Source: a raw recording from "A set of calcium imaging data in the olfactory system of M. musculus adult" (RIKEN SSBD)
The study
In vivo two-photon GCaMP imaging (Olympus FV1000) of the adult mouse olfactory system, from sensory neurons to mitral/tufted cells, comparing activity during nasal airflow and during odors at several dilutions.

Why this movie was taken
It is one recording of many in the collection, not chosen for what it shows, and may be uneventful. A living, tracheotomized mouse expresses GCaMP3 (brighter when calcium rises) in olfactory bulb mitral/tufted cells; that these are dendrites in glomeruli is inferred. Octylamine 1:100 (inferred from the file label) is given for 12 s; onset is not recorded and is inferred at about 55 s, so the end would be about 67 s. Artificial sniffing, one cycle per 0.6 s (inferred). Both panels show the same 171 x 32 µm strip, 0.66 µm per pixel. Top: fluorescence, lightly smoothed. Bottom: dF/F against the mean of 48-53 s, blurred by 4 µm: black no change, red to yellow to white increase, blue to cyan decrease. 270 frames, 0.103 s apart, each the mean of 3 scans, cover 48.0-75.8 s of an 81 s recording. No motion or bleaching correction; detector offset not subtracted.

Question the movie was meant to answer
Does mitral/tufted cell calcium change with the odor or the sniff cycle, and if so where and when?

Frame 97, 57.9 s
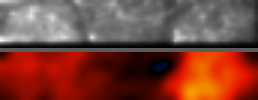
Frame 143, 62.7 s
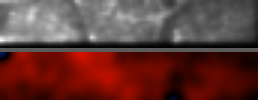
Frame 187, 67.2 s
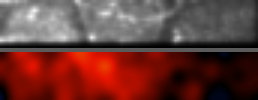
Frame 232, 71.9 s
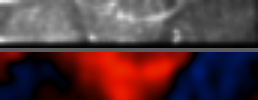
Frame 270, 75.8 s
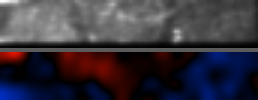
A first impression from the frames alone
The middle glomerulus responds most strongly after the odor should have ended. Seen: mitral/tufted calcium in the middle glomerulus climbs from about 67.2 s to about 65% above reference near 68.5 s, against about 26% at onset and 20-30% during the odor. It then decays over about 6 s while still pulsing with the sniff. The notes put the onset and late rises about 12 s apart in four recordings, which ties the late rise to the end of the stimulus. Inference: this could be release from inhibition, a change in valve flow, or recovery of overdriven sensory neurons. In the last case, a high-affinity input would fire briefly, fail by depolarization block or saturation at 1:100, and fire again as octylamine washes out. That idea would join the brief onset, the weak middle phase, the large late rise and the slow decline in one mechanism. Strong odor is known to be able to push sensory neurons into spike failure.

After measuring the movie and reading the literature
A glomerulus that fires most after odor ends
In all four recordings of one patch of a mouse's smell center, a strong odor gave one spot only a brief burst, and its biggest activity came about 12 seconds later, when the odor should have stopped; by then the spot's sniff rhythm had turned upside down while its left neighbor's had not.

What is missing comes first: no dilution series, blank, valve record or sensory-axon movie could be opened, so the cause is untested, and everything below is one field in what is presumably one mouse.

Three neighboring glomeruli meet the same strong octylamine pulse and behave differently. The left answers at once. The right waits 2-3 s, then peaks and fades during the pulse. The middle gives a small burst at onset (31%), stays weak (mean 19%), and 12 s after its onset rises to about 75%, then decays over more than 6 s.

The first reader's observation holds in 4 of 4 recordings: the late peak is 2.5-2.9 times the onset peak. Onset varied by 0.7 s, yet the late rise followed 11.9-12.0 s later each time. This matches the stated pulse length, so the rise very probably marks odor removal. It stops at the glomerular borders, and the measured drift cannot produce it.

One further measurement changes the picture. Before odor, left and middle pulse together with the sniff. In 4 of 4 the middle rhythm then shrinks, passes through zero 3-4.5 s after onset, and returns half a cycle away (171-189 deg), staying there through the late response. Baseline halves, odd and even frames and other frequencies served as controls. The left keeps its phase within about 30 deg in long windows, though its late rhythm is barely above noise. So the pulsing seen in the late response is not the resting rhythm carried on a larger signal.

On mechanism, a flow change is unlikely, because the left shows no lasting rise, though it blips near offset in two trials. Overdrive of a sensitive input explains the burst, the reversal and the washout rise together; I give it about 40%. Against it, the normal phase had not returned by the end, the level during odor varied from 5 to 19% across trials, and published silencing was strongest in mutant neurons under mechanical stimulation. Inhibition released at offset gets about 35%: published pharmacology supports a circuit origin of suppression, and the strand dips clearly below baseline in 2 of 4. The right glomerulus is a poor candidate inhibitor, being nearly at baseline before the late rise; the left is only partly excluded, at 12% in two trials.

The nearest paper opened reports OFF responses and rebound in cells around glomeruli. The offset burst is thus a new case of a known kind. What I did not find in print, from keyword passages only, is a glomerulus that reverses its sniff phase during a pulse and keeps it through the offset burst. The probable source paper, on phase coding, could not be opened and may show it.

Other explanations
Inhibition within the bulb, released at offset (about 35%). For: strand dip, clear in 2 of 4; rebound known in nearby inhibited cells; a check as above; lateral inhibition from odor-driven glomeruli inferred in PMC12236928. Against: in the last seconds before the late rise the right glomerulus is nearly at baseline (65-67 s: 4, 5, 2, 1%), and the left is at -1 to 4% in two trials but still 12% in the other two, so the left is only partly excluded. The reversed rhythm persists after both fade. An unseen glomerulus or local circuit is possible; PMC8059884 found M/T suppression nearly always matched by less glutamate.
Receptor-level inhibition with rebound, with or without a separate late-phase excitation (about 15%). For: passage through an amplitude null, not gradual rotation. Against: the first excitation needs another cause.
Valve or airflow change (about 5%). For: the left shows a short blip at 67-68 s in _9 and _10 (means 14, 24%), absent on average in _6 and _7 (3, -2%). Against: the middle rise lasts over 6 s without a lasting left rise.
Response delayed from onset and not tied to offset (about 5%): pulse length never varied, so not excluded.
Motion, saturation, bleaching, display (<2%): checks.

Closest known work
All openings were keyword passages, not whole papers.
Nearest: PMC3578271 (opened): juxtaglomerular neurons with OFF responses whose latency follows pulse length; rebound firing in 4 of 7 inhibited cells. Same: excitation at odor end. Differs: juxtaglomerular cells, typically 2 s pulses; no sniff-phase reversal in the passages.
PMC8059884 (opened): glutamate onto M/T dendrites; higher concentration raises adaptation and lowers coherence with inhalation; biphasic in 3.5% of pairs. Differs: no offset peak or reversal in passages.
PMC8578712 (opened): suppressive M/T responses eliminated by glutamate receptor block; OSN input sets most inhalation dynamics.
PMC7198493 (opened): depolarization-induced silencing of sensory neurons, chiefly without OMP.
PMC6397952 (opened): 46 of 49 concentration-change responses fire less for decrements, opposite to ours.
PMC3610170 (opened): offset responses in awake mice can come from sniff bursts.
PMC6597857 (opened): inhalation-linked suppression in 9% of mitral and 2% of superficial tufted cell-odor pairs; no offset burst in passages.
Others opened without a match in passages: PMC4585128, PMC5890244, PMC5719977, PMC8369031, PMC10957668, PMC12236928. Inagaki 2020: citation only.
Left as possibly new: reversal of sniff phase within one glomerulus during a pulse, kept through its offset burst.

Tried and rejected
Motion as source (drift at most 0.3 um). Sniff-clock slip (left phase kept, with the weak-signal caveat). A first fit at 1.692 Hz gave a false steady phase drift in the responding glomeruli; refit at 1/0.6 s after baseline frequency measured 1.65-1.68 Hz. Right-glomerulus inhibition as the offset gate. Global flow change.
Averaging or excerpting: each frame averages 3 scans (0.103 s) and samples a 0.6 s cycle about 6 times, so a 180 deg change is not aliasing; odd and even frames agree, and the left glomerulus, processed identically, does not flip. The excerpt ends at 75.8 s of 81 s, so the return to normal phase cannot be judged. Single-plane strip: a small focus change cannot be measured, but a uniform one would not affect one glomerulus only. Undersubtracted detector offset would lower dF/F, not invert phase.
Right glomerulus falls to -6 to -10% after offset in 4 of 4; bleaching or lost residual response could explain it.

